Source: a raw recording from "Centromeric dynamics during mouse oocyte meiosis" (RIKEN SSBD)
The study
Confocal time-lapses of mouse oocytes in meiosis, on SUMO, the PIAS ligases, Sgo2 and PP2A at centromeres, and on centromeric cohesion.

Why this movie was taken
The file name marks it as a localization recording for Fig. 1B, one of several of oocytes expressing mEGFP-tagged PIAS1, PIAS2, PIAS3 or PIAS4. Left panel: fluorescence, a maximum projection of 17 planes 1.5 µm apart, so depth is lost. Green is mEGFP-PIAS1; magenta is not named and is probably H2B-mCherry (chromosomes). Right panel: transmitted light, middle plane only. Field 33 µm, 0.128 µm per pixel. 217 frames, about 2.99 min apart, 0 to 646.8 min; 113 are missing and black, leaving about 104 usable. The meiotic stage at the first frame is not recorded, and no drug or other treatment is stated. Jumps of the whole field are probably the microscope re-centring. Images are smoothed, gamma 0.8, with one fixed contrast per channel for this movie, so a weak channel can show mostly background. Bleaching is uncorrected, so dimming alone may not mean loss of protein. The recording was not chosen for what it shows and may be uneventful.

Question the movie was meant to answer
Where is mEGFP-PIAS1 in the oocyte relative to the magenta signal, and does its distribution or brightness change over time?

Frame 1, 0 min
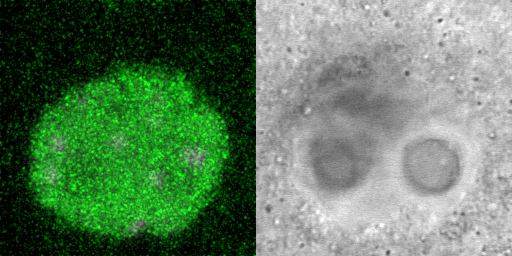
This mouse oocyte is still in prophase I with an intact nucleus, the germinal vesicle. High cAMP normally holds Cdk1 low at this stage. On release, Cdk1 activation breaks down the envelope, bivalents condense and a spindle forms. Cohesin is then cut along the arms at anaphase I, while Sgo2 and PP2A protect it at centromeres until meiosis II. SUMO conjugation modifies many chromosomal proteins, and PIAS1 is one of the E3 ligases that help choose the targets. The movie asks where PIAS1 resides and whether it follows the chromosomes.

For now, mEGFP-PIAS1 is concentrated in the nucleus, filling a body about 25 by 21 µm with a sharp edge against near-background cytoplasm, so the envelope is still an effective barrier and the protein is probably being imported and retained. Transmitted light supports this stage: two large, round nucleolus-like bodies lie in a clear nucleoplasm surrounded by granular cytoplasm. The probable H2B signal marks about eight compact foci, probably chromocentres, scattered through a fainter nuclear haze. They do not form a ring around either nucleolus-like body, which resembles the non-surrounded-nucleolus configuration, known to mature less reliably than the surrounded one (PMC4016838), although a projection can hide a partial ring. PIAS1 shows no obvious enrichment on the foci; its pool looks mainly nucleoplasmic. No spindle or aligned chromosomes are present.

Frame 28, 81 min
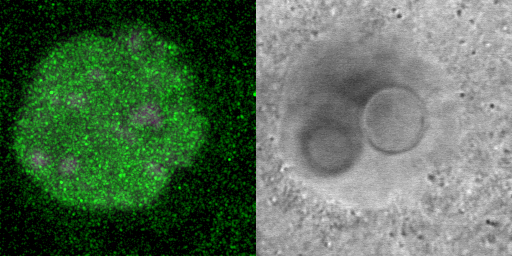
The oocyte remains in prophase I: PIAS1 still fills a sharply bounded germinal vesicle and the nucleolus-like bodies persist, so the envelope has not broken down. Known Cdk1-driven dissolution of nucleolus and envelope has therefore not visibly happened here, whether because the oocyte is still held in arrest or because it is only slowly approaching release.

Inside, the two nucleolus-like bodies have come close together, from about 12 to 9 µm between centres, mostly before 54 min, without fusing. Nuclear stirring by cytoplasmic actin could do this, though rotation or a focus change could contribute. The nuclear margin has also become uneven, with a shallow indentation, probably reflecting cytoskeletal forces on the envelope.

Nuclear PIAS1 is about 30% dimmer, with no clear rise in cytoplasm. Bleaching could do this, but so could slow export or turnover: the cytoplasm of a mouse oocyte has roughly 30 times the volume of this nucleus, so protein leaving the nucleus would be diluted almost beyond detection. PIAS1 still does not concentrate on the probable H2B foci, which remain scattered chromocentre-like patches without condensed bivalents.

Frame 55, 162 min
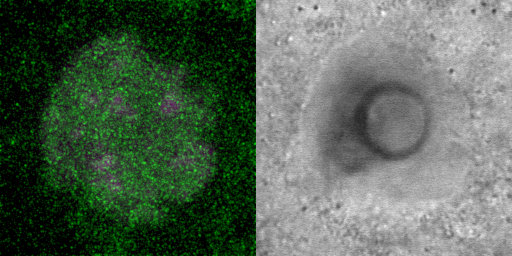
The oocyte still keeps an intact germinal vesicle, now well over two and a half hours into the recording. A prominent nucleolus-like body persists and the clear nucleoplasm still excludes cytoplasmic granules, so envelope breakdown has not occurred and a maintained prophase arrest looks increasingly likely.

The nucleus remains mechanically active. Its outline is more lobed, and the nucleolus-like bodies and chromatin patches have changed arrangement. The bodies come into focus alternately, and one is now only a blurred shadow beside the other, which suggests rotation or movement in depth rather than fusion or dissolution. Cytoskeletal forces could drive this, although focus drift could contribute.

Nuclear PIAS1 keeps dimming while the surrounding cytoplasm looks slightly brighter. Bleaching probably still contributes but would not explain a cytoplasmic rise, so slight leakage or reduced import is possible; noise and focus leave this uncertain. The probable H2B patches stand out more mainly because PIAS1 has faded. They remain diffuse, with neither clear PIAS1 enrichment nor condensed bivalents.

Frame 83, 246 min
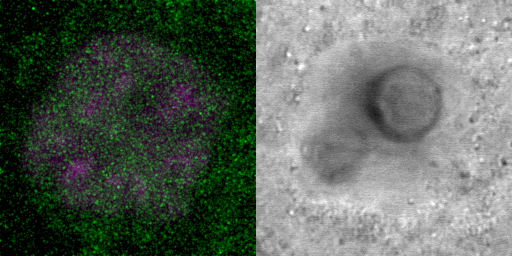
The oocyte is still in prophase I about four hours in: the nucleus excludes cytoplasmic granules and keeps its nucleolus-like bodies, so arrest persists. These bodies have moved apart again, from roughly 7 to 12 µm between centres, mostly after 189 min. Their earlier approach was therefore reversible and not a step toward fusion. Cytoskeletal stirring or nuclear rotation probably underlies both this and the smoother, less indented envelope.

Nuclear PIAS1 has faded further. Its excess over cytoplasm had halved by about 130 min and is now only about one seventh of its starting value, although the nucleus is still roughly 1.7 times as bright as the surrounding cytoplasm. Bleaching probably contributes, but weaker nuclear retention remains possible. The thinner signal exposes a darker region matching the large nucleolus-like body, suggesting PIAS1 is depleted there and occupies mainly nucleoplasm.

The probable H2B haze has grown since the start while the brightest foci have not, so the foci stand out less from the nucleoplasm than before. Continued reporter synthesis and import, spreading through dispersed chromatin or as an unbound pool, would explain this better than compaction. Chromatin clusters beside both bodies without clear PIAS1 enrichment or condensed bivalents.

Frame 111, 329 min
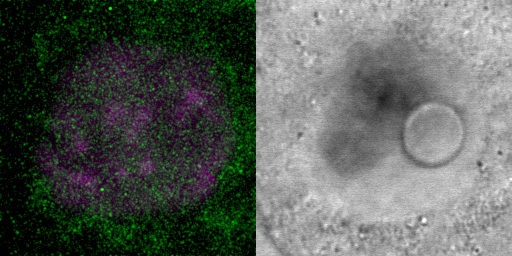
The oocyte stays in prophase I past five hours: its germinal vesicle still excludes cytoplasmic granules, and the large nucleolus-like body keeps its sharp, round outline. That body has moved several micrometres within the nucleus while the blurred second one shifted little, so local stirring or rolling in depth fits better than rigid rotation of the whole nucleus. The body's changed rim and slightly smaller outline probably reflect focus, not dissolution. The dark shadow once against its edge now lies apart. The probable H2B signal leaves a gap at the large nucleolus-like body but none at this shadow, so the shadow is probably an out-of-focus object above or below the nucleus, not a further nucleolus-like body.

PIAS1 has lost most of its nuclear excess: the nucleus is now only slightly brighter than the cytoplasm on one side, though still clearly brighter than on the other. The probable H2B haze still ends sharply at the nuclear margin, arguing against rupture, although chromatin-bound H2B would say little about a slow leak. Bleaching, or selective loss or export of PIAS1, remain possible. Chromatin patches have rearranged without clear PIAS1 enrichment or condensed bivalents.

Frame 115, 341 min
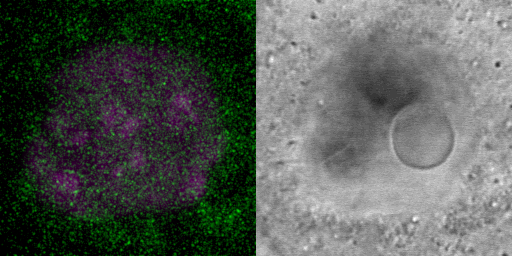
The oocyte remains in prophase I, with no sign of envelope breakdown over these 12 minutes. The probable H2B haze still ends at the nuclear margin, and its patches keep much the same arrangement without condensing into bivalents. These patches and the large nucleolus-like body shifted together by about 1.5 µm, mostly by 338 min, so the nucleus was displaced largely as a unit, or the field drifted, rather than being strongly stirred inside.

The nuclear outline was indented beside a lobe at 338 min and smoother three minutes later, so the envelope still seems to flex, probably under cytoskeletal forces. The nucleolus-like body's halo thinned to a fine rim after 338 min, which fits a change in focus better than dissolution.

PIAS1 in the nucleus stays close to the level of the brighter cytoplasm beside it and above that of the dimmer side, without clear enrichment on chromatin.

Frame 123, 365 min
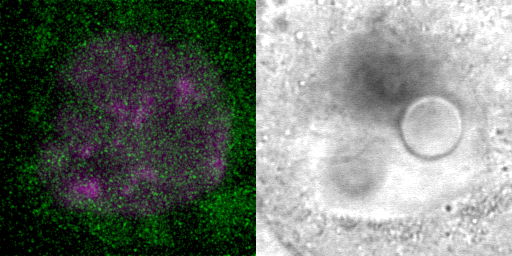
The oocyte stays in prophase I past six hours, and its nucleus now seems to turn largely as a unit. After allowing for a shift of the whole cell, shown by the oocyte's edge entering the field, three chromatin patches near the nuclear margin have moved the same way around the centre, by roughly 10°. Cytoskeletal forces on the envelope are a likely cause, and they may also have deepened the indentation between two lobes. The nucleolus-like bodies fit this less exactly, so some local movement or a focus change remains likely.

The blurred second body now has a rounder outline, matching a gap in the probable H2B haze with bright chromatin at its side, which strengthens its identification as a nucleolus-like body. Chromatin has not condensed into bivalents; it looks brighter, but PIAS1, cytoplasm and transmitted light all brightened together, so this is illumination and not new H2B.

PIAS1 shows no recovery in the nucleus relative to cytoplasm: patches of cytoplasm on one side are as bright or brighter, while the other side stays dimmer, and no chromatin patch is clearly enriched. The sharp H2B boundary still argues against envelope breakdown.

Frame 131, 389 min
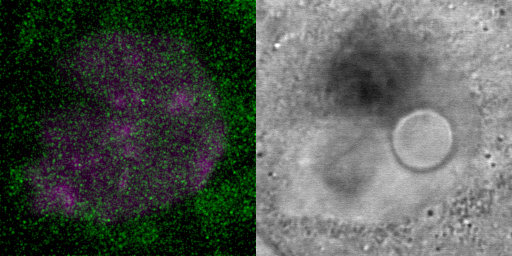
The oocyte is still held in prophase I past six hours, and the clearest change is in the shape of its nucleus. The indentation between its two lobes has deepened into a cleft several micrometres long, evident by 374 min and still present at 389 min, so it outlasts the brief flexing seen earlier. Cytoskeletal forces on a pliant envelope probably cause this. The probable H2B haze still stops at the cleft's edge, which argues for infolding rather than rupture.

The chromatin patches no longer fit the unit-like turning I proposed at 365 min: the two on the side away from the cleft drew about 2 µm closer in projection, while the one in the lower lobe moved away from them. Local deformation or tilting is more likely. The patches remain diffuse, and the large nucleolus-like body stays intact.

PIAS1 shows no recovery in the nucleus and no enrichment on chromatin. It is dim in the cytoplasm beside the cleft but brighter on the opposite side, so nuclear contrast depends on which cytoplasm is compared.

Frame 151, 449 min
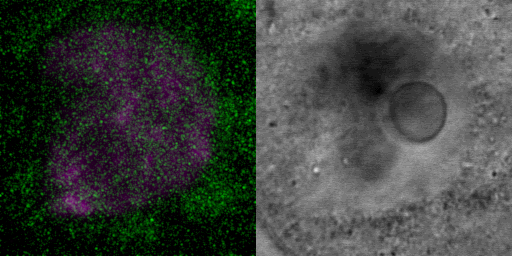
The oocyte is still in prophase I at about seven and a half hours, and its envelope keeps being reshaped without breaking down. The narrow cleft began to widen soon after 389 min, was an open wedge by about 404 min and then rounded into a broad concavity, while staying about 4–5 µm deep. The lower lobe drew in by roughly 4 µm and the upper one extended only slightly. The infolding was therefore long-lived but not fixed, as expected if shifting cytoskeletal forces act on a pliant envelope. The probable H2B haze still follows the new outline.

Inside, the two nucleolus-like bodies approached gradually from about 10 to 8 µm between centres, as they have before, without fusing. The large one stays sharply round, and its darker interior probably reflects focus or illumination. Chromatin in the lower lobe now forms two neighbouring patches, while the patch near the large body has become less distinct; neither amounts to condensed bivalents.

PIAS1 shows no nuclear recovery or clear chromatin enrichment; the nucleus matches the cytoplasm opposite the concavity, apart from brighter local patches there, and remains brighter than the cytoplasm inside the concavity.

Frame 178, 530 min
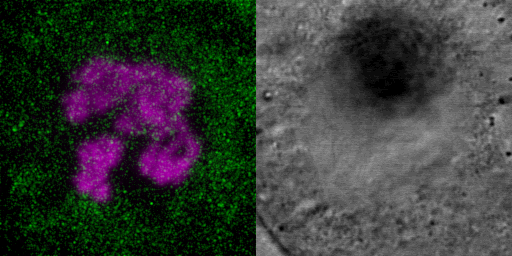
The oocyte has left prophase I: its chromatin compacted inside the nucleus first, and the germinal vesicle then broke down. The probable H2B area shrank slowly after about 475 min. From about 497 to 515 min it became lobed and drew away from a nuclear outline that transmitted light still shows, while the large nucleolus-like body was still sharply round. That body faded by 521 min, was a remnant at 527 min and was gone at 530 min, along with the nuclear outline, leaving a granule-poor zone. The second body and the concavity in the envelope had also gone by then. Loss of both bodies together with the outline fits dissolution better than focus. Rising Cdk1 activity is the likely driver, so the earlier arrest was a long delay, with no recorded cause for its end.

The H2B haze has given way to bright, thick masses, with the area chromatin covers falling from about 415 to 220 µm², most steeply after 521 min. Chromatin compaction, with unbound H2B dispersing through the opened envelope, would explain this. Individual bivalents are not resolved, and no spindle is evident.

The remaining nuclear PIAS1 also dispersed at breakdown: its signal over the chromatin roughly halved between 515 and 530 min while the surrounding cytoplasm hardly changed. Part of the pool had therefore stayed nuclear until the barrier opened. PIAS1 does not follow the condensing chromatin.

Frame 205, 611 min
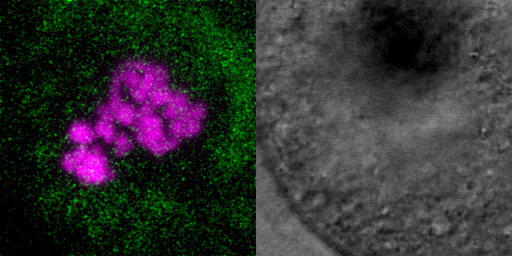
The oocyte has entered prometaphase I. By 545 min the thick chromatin masses had separated into discrete rods, a ring and rounded bodies, probably individual or grouped bivalents now condensed enough to distinguish. They first spread slightly, to about 24 by 18 µm at 566 min, then gathered from about 581 min into a tighter, elongated cluster, about 20 by 13 µm at 611 min, as a bar of chromosomes on one side and a small group on another were drawn inward. In other mouse oocytes, microtubules from many organizing centres collect chromosomes this way while building an acentrosomal spindle. That probably happens here too, although microtubules are unlabelled and no spindle outline is clear. The chromosomes have not aligned on a metaphase plate.

The PIAS1 channel remains brightest in peripheral cytoplasm, leaving a dim zone around the chromosomes. Its signal is no higher over chromatin than in that zone and does not rise with H2B brightness, so neither binding nor bleed-through is detectable. The zone stays dim although the envelope opened more than an hour earlier, so the peripheral signal is not freely mixing: it may be PIAS1 held on organelles, or organelle autofluorescence, and not a soluble pool. No centromere-like foci are evident.

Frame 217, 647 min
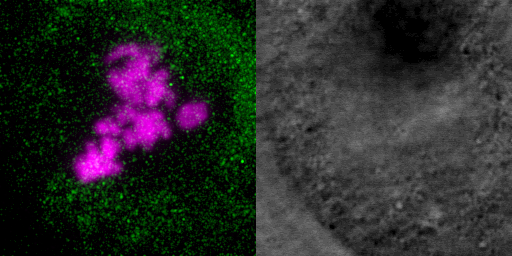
The oocyte remains in prometaphase I as the movie ends, about two hours after envelope breakdown, and its chromosomes are still being rearranged rather than steadily gathered. By 623 min a smooth oval body about 4 µm across, probably one or a few bivalents, lies separate from the main group. It stays roughly 6–7 µm from the nearest large mass, centre to centre. Meanwhile the main group's long axis turns gradually by roughly 20–30° and stays about 20 µm long. Pushing and pulling by microtubules of an immature spindle could explain this, but overlap and tilt in depth limit the reading. No metaphase plate or chromosome segregation appears, as expected for mouse oocytes, whose prometaphase typically lasts several hours.

The PIAS1 channel stays brightest in peripheral cytoplasm. Over the chromosomes it is no brighter than in the dim zone around them, and brighter chromosomes carry no more of it, so neither chromosomal binding nor bleed-through is detectable. Isolated bright specks do not persist between frames, so they are probably noise, not centromeres. In two of three other recordings of mEGFP-PIAS1 oocytes, clear chromosomal foci appear only about seven hours after breakdown, so their absence here may simply reflect the early stage.

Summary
This mouse oocyte begins in prophase I, when low Cdk1 activity normally keeps the germinal vesicle intact and the chromatin uncondensed. Its chromatin foci were scattered, without a ring around either nucleolus-like body. The nucleus kept its boundary and nucleolus-like bodies for more than eight hours. Within it, those bodies approached, separated and approached again without fusing. The envelope folded into a cleft by 374 min, which opened into a wedge by about 404 min and a broad concavity by 449 min, probably under cytoskeletal forces. Meanwhile, mEGFP-PIAS1 lost most of its nuclear excess by about 250 min, while the probable H2B haze grew.

Chromatin began to contract at about 475 min and had drawn away from the still visible nuclear outline by 515 min. Between 521 and 530 min the outline and nucleolus-like bodies disappeared, probably through rising Cdk1 activity, and the remaining nuclear PIAS1 dispersed. By 545 min discrete chromosome masses were visible, probably single or grouped bivalents. They spread slightly, drew into a tighter cluster by 611 min, and one body then lay apart from 623 min. The movie ends in prometaphase I, with no metaphase plate or segregation. Spindle microtubules are unlabelled, so their role is inferred.

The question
The movie answers this partly. PIAS1 starts as a strong, mainly nucleoplasmic pool, at most about 10% brighter on chromatin foci than beside them at any time before breakdown. Its excess over cytoplasm halves by about 130 min and is about one seventh by 251 min, after which the nucleus roughly matches the brighter side of the cytoplasm. The remainder roughly halves between 515 and 530 min, at breakdown. The cytoplasm rises by at most about a third, on one side. Because it is some 30 times larger than the nucleus, that neither proves nor excludes redistribution; bleaching, export and turnover all remain possible. After breakdown the signal is mainly peripheral and could be partly autofluorescence. Over chromosomes it is no higher than in the dim zone around them and does not follow H2B brightness, so neither binding nor bleed-through is detectable up to 647 min. Metaphase I and later stages are not covered. In two of three other recordings of this construct, chromosomal foci appear about seven hours after breakdown, so this movie ends too early to test that.

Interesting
First, PIAS1 lost most of its nuclear enrichment hours before envelope breakdown, whereas in three other PIAS1 recordings the main loss accompanied breakdown. Bleaching, export, reduced import or nuclear turnover could explain the slow phase. I am confident of the change, not its mechanism. Bleaching controls, photoconvertible PIAS1, export inhibition and staining of endogenous PIAS1 would test it.

Second, the nucleus deformed and its nucleolus-like bodies moved reversibly. This could reflect a soft envelope pushed by actin or microtubules. I am confident of the reshaping, less so of the internal motion, because focus and rotation interfere. Three-dimensional imaging with an envelope marker, with and without actin or microtubule inhibitors, would separate these.

Third, envelope breakdown came about 525 min into the recording, whereas the three other PIAS1 oocytes broke down within about 95 min. Those appeared to have chromatin around a single nucleolus-like body; this one did not. That configuration is less competent, but its published delay is only about 17 min (PMC4016838), so it does not explain the timing alone. Lingering arrest, imaging stress or PIAS1 overexpression could add to it. The timing is clear, the cause a guess. A recorded release time, DNA staining to score chromatin configuration, a Cdk1 activity sensor, and uninjected and catalytically inactive PIAS1 controls would help.

